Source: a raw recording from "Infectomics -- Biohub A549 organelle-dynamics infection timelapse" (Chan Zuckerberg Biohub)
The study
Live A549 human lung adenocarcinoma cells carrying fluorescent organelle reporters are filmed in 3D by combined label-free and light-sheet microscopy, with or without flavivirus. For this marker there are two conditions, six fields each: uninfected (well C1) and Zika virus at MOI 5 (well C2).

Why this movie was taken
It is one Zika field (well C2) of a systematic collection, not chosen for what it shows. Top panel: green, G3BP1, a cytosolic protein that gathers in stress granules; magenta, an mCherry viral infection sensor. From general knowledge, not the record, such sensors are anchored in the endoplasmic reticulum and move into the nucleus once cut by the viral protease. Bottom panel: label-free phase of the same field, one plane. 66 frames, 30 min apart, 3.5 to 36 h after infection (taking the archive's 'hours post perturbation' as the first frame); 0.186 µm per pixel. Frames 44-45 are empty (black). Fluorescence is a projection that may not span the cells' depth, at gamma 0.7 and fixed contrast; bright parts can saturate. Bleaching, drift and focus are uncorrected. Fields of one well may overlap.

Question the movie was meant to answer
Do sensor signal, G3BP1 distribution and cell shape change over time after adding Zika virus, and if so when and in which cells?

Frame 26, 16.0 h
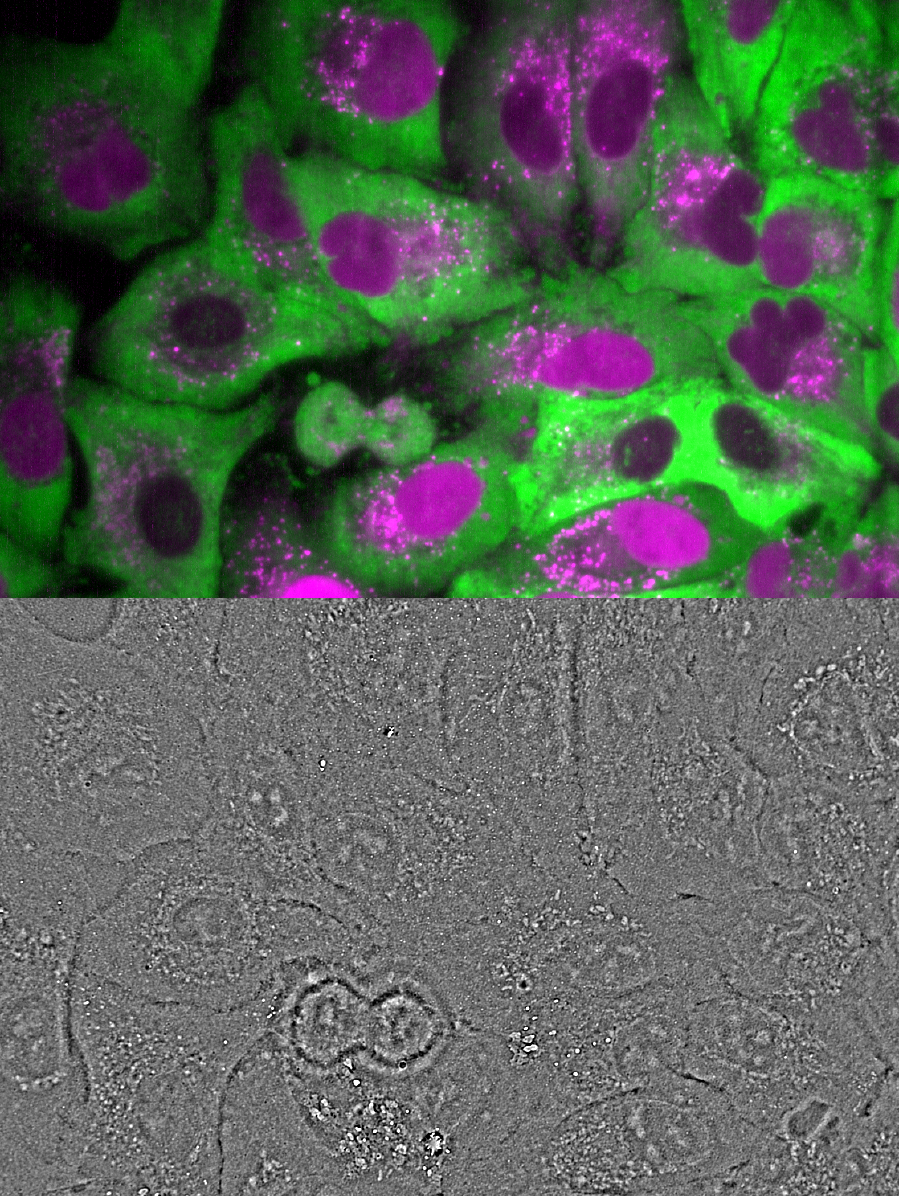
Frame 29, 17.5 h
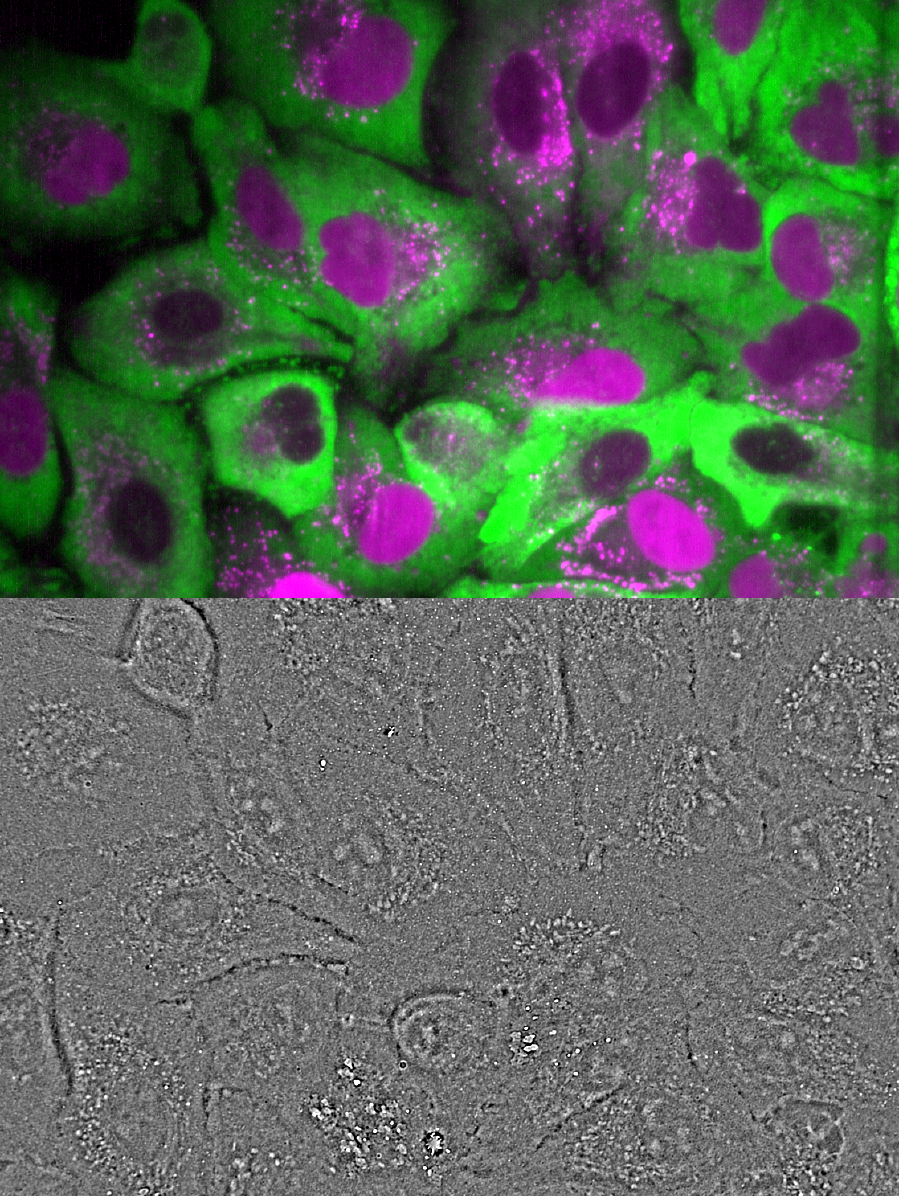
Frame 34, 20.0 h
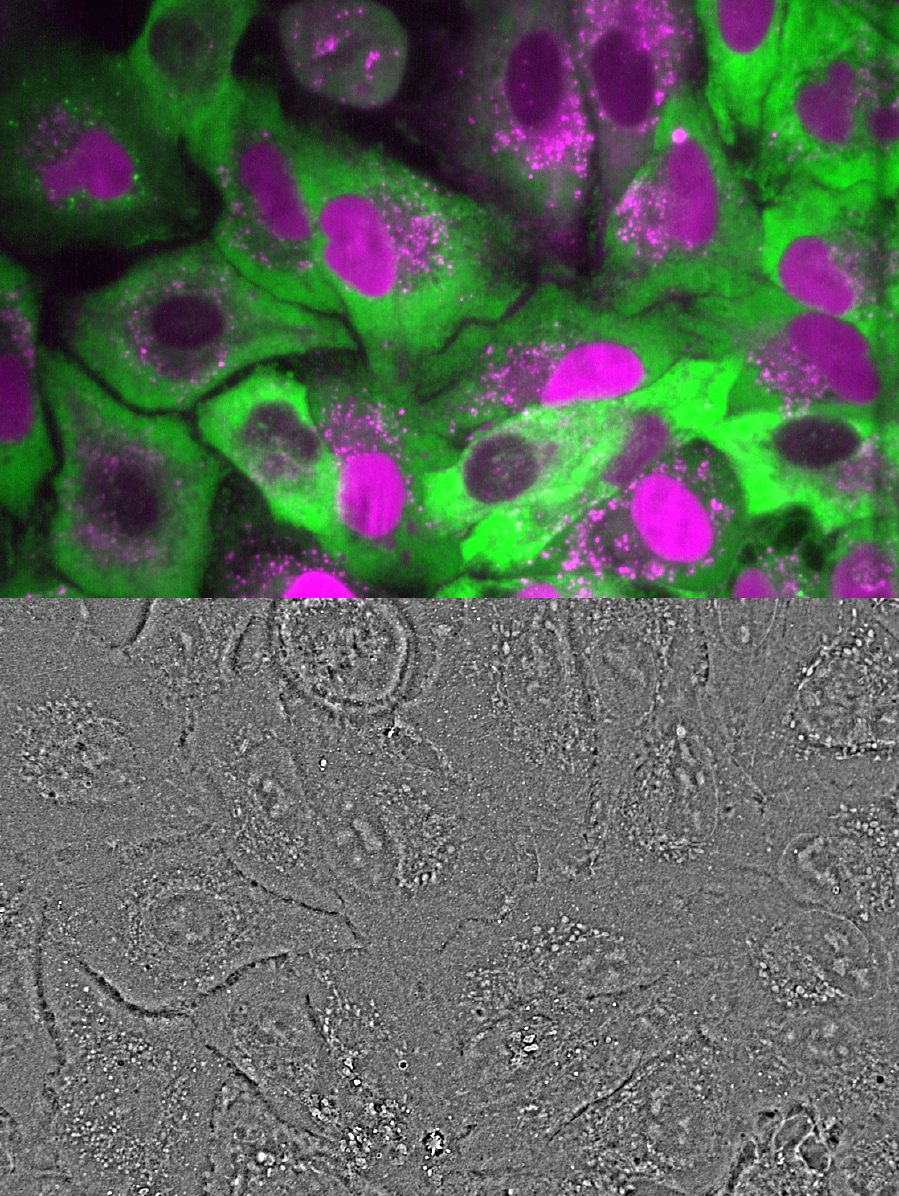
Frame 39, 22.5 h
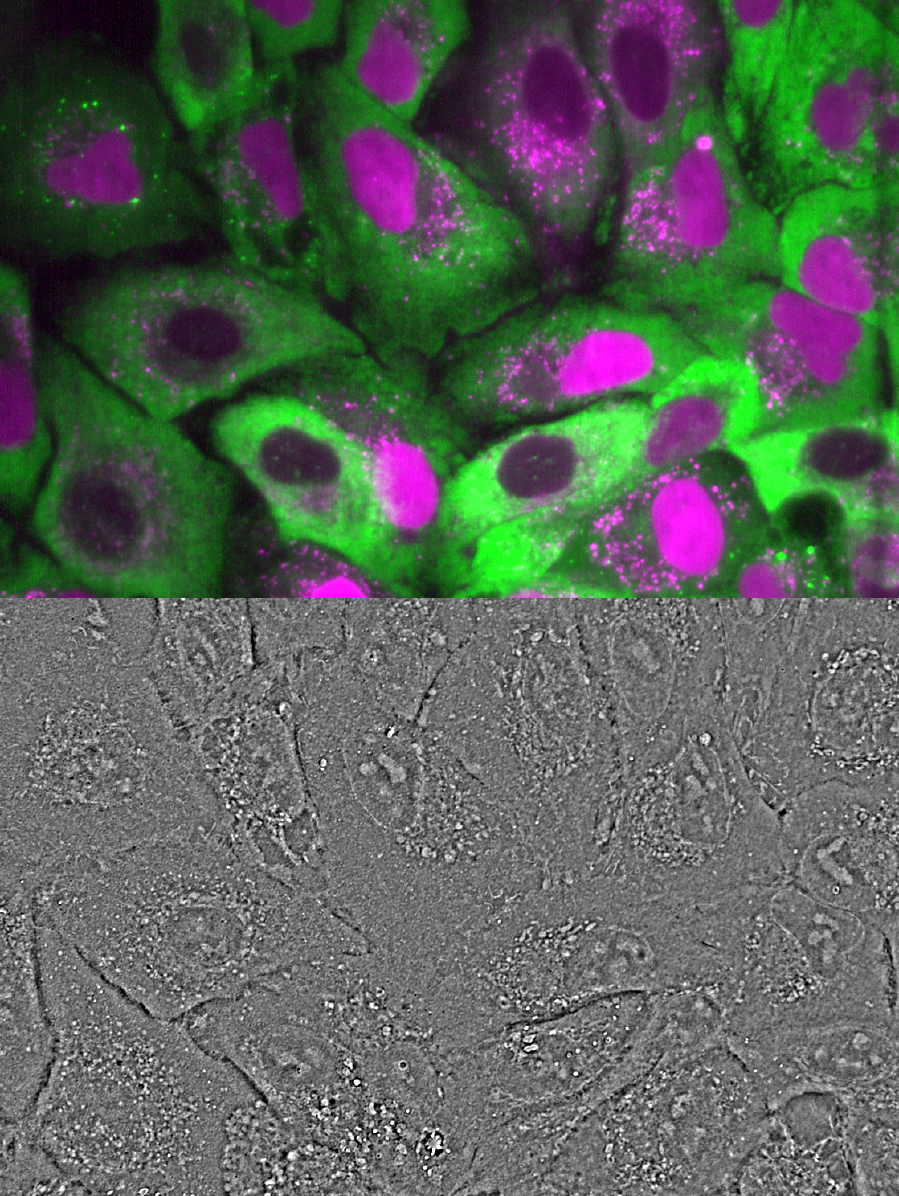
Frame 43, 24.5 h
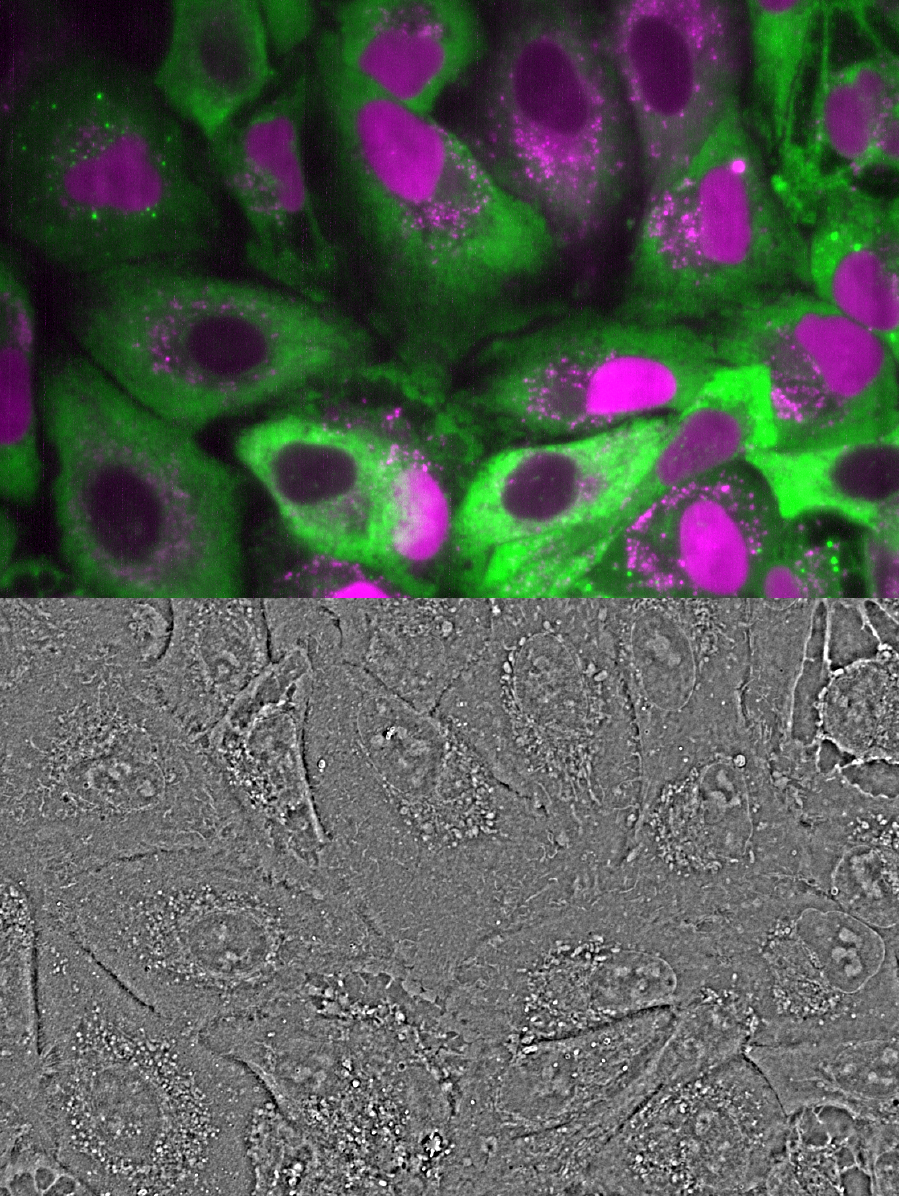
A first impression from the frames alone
A sharply bounded, G3BP1-depleted compartment sits against the brightest nuclei for many hours. Frames: next to the central bright nucleus a rounded zone loses G3BP1, stays pressed against the nucleus from about 21 h to 36 h, and has sensor puncta mostly around rather than inside it. A similar zone sharpens beneath the heart-shaped nucleus, whose contour bends around it. Established: flaviviruses build perinuclear ER-derived replication compartments. Inference: cytosol may be excluded by packed membrane. Golgi or lysosome crowding is the main alternative, since fainter zones occur in uninfected cells.

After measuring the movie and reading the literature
Pale zone beside nuclei of Zika-infected cells
In a few cells of a Zika-infected well, a rounded patch beside the nucleus holds little of the cytosolic protein G3BP1 and becomes ringed by sensor dots, which resembles the already described viral replication compartment, but no viral marker was filmed and most sensor-positive cells did not clearly show it.

The test that would settle the cause, a viral, ER, Golgi or lysosome label, cannot be run on these movies. The quantitative comparisons I could run did not separate infected from uninfected cells. What follows is what can be seen.

Many cultured cells have a crowded patch beside the nucleus where Golgi and endosomes gather. In the central cell, sensor puncta first fill this site. Between about 16 and 20 h a clear area opens among them; by 21 h it is a rounded, puncta-poor zone against the brightening nucleus, persisting to 36 h. G3BP1 there is 0.22-0.36 of hand-placed cytoplasmic references, with puncta 0.23-0.60 of their rim peak. In the heart-shaped cell G3BP1 is about half, the zone is hollow only from about frame 59, and the heart's notch faces away from it. The first reader was right about the central cell and overstated the second.

How common is it? Partly blind scoring found 4 of 21 sensor-positive crops clear (3 distinct cells), 2 of 10 sensor-negative and 0 of 16 uninfected. By eye, 2 of 2 other Zika fields have an example. Uninfected cells show dim juxtanuclear areas, some beside concave nuclei, but filled with puncta. Thus dimming and indentation do not mark infection; the hollow form might. Against this, hand-measured depth overlaps uninfected zones (with poor reference spots), and an automated detector called 43% sensor-positive and 48% uninfected cell-frames, though it failed to isolate the visible structure. There is one infected well.

The best guess is an ER-derived replication compartment. The nearest work opened, PMC8699624, describes one large ER body beside an often bean-shaped nucleus by 24 h, but in 79% of infected cells, far more than the clear zones here. Live imaging has shown such compartments growing and merging (PMC10754076), and Golgi lies at the surface or core of a related structure (PMC13517270). Ordinary organelle crowding remains a serious rival, since the zone begins at that site and the central nucleus was already concave there. Projection over unknown depth could contribute to the dimness, but does not readily explain a puncta rim that moves with the cell.

What is left as new is small: bulk G3BP1 depletion followed live, whereas staining and fractionation placed G3BP1 with replication sites in Huh7 cells (PMC6613768). Exclusion of G3BP1 is untested; an inert cytosolic reporter with SEC61 or dsRNA staining would decide. The record has no paper.

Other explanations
1. Ordinary crowding of Golgi, endosomes and lysosomes at the cell centre, about 33%. For: uninfected cells show juxtanuclear G3BP1 dimming and nuclear concavity, the zone starts at that site in an already concave nucleus, and sensor-negative cells can score positive. Against: uninfected zones seen are puncta-filled and diffuse-edged.
2. Golgi dispersal or another stress response without a viral compartment, about 9%. Untested without markers.
3. Projection or thickness effect, or a nuclear lobe or other cell in depth, about 3% as the whole cause. A projection over unknown depth can lower G3BP1 wherever the cytosol is thin, so it could contribute to the dimness. It does not readily explain a rounded patch with a puncta rim that accompanies a moving nucleus for about 15 h. Sensor there is far below nuclear level; phase shows no clear vacuole outline.
Saturation affects the magenta nucleus, not the green zone; bleaching does not make a local patch; 30-min sampling and two empty frames (44-45) do not create it.

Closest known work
PMC8699624 (opened): nearest. In Zika-infected SNB19 cells most ER gathers in one large compartment beside the nucleus (23% of infected cells at 12 h, 79% at 24 h), toroidal or spherical, the nucleus typically bean-shaped against it. Same: place, time, shape, sometimes indentation. Differs: ER and viral markers, other cell line, far higher frequency, no G3BP1. Left as new: only bulk G3BP1 depletion followed live.
PMC10754076 (opened): live imaging of Zika ER clusters merging into perinuclear main replication compartments. Differs: ER marker, multi-site origin.
PMC13517270 (opened): NS3 alone makes a similar juxtanuclear structure; Golgi lies at its surface or core (identity of the puncta here is unknown).
PMC8435300 (opened): EM shows large viral factories with mitochondria outside and Golgi mostly lost.
PMC6613768 (opened): G3BP1 with Zika replication sites by staining and fractionation in Huh7, apparently opposite; compatible only if a minor pool remains.
PMC9640912 (opened): sensor of the general design described; perinuclear ER signal rises with nuclear reporter in dengue.
PMC11578589 (opened): cage-like perinuclear compartment in Zika; no G3BP1 depletion in the passages read.
PMC7708840 and PMC10830107: seen in search only.

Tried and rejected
Automated darkest-spot detector over five movies: 43% (60 of 138) sensor-positive, 47% (104 of 220) sensor-negative and 48% (126 of 262) uninfected cell-frames called clear. No infection effect; it also picked ordinary dim spots, so it failed as a detector and cannot rule the zone in or out.
Automatic tracking: spot jumps outside the zone, early frames lost.
First hand ROIs: partly misplaced and discarded, especially in other3 and other4.
Final hand comparison: main cells 0.22-0.48; other3 0.25-0.70; other4 0.83-1.13 (not depleted against the spots used, which may lie in thin areas or gaps). Uninfected spots with usable references 0.22-0.87, overlapping; two others above 2 and one 1.39 are misplaced. Most uninfected puncta ratios were undefined. Zone/cytoplasm p=0.28, and repeated cells are not independent.
Phase: granules ring the zone, no distinct dense body in the one plane.

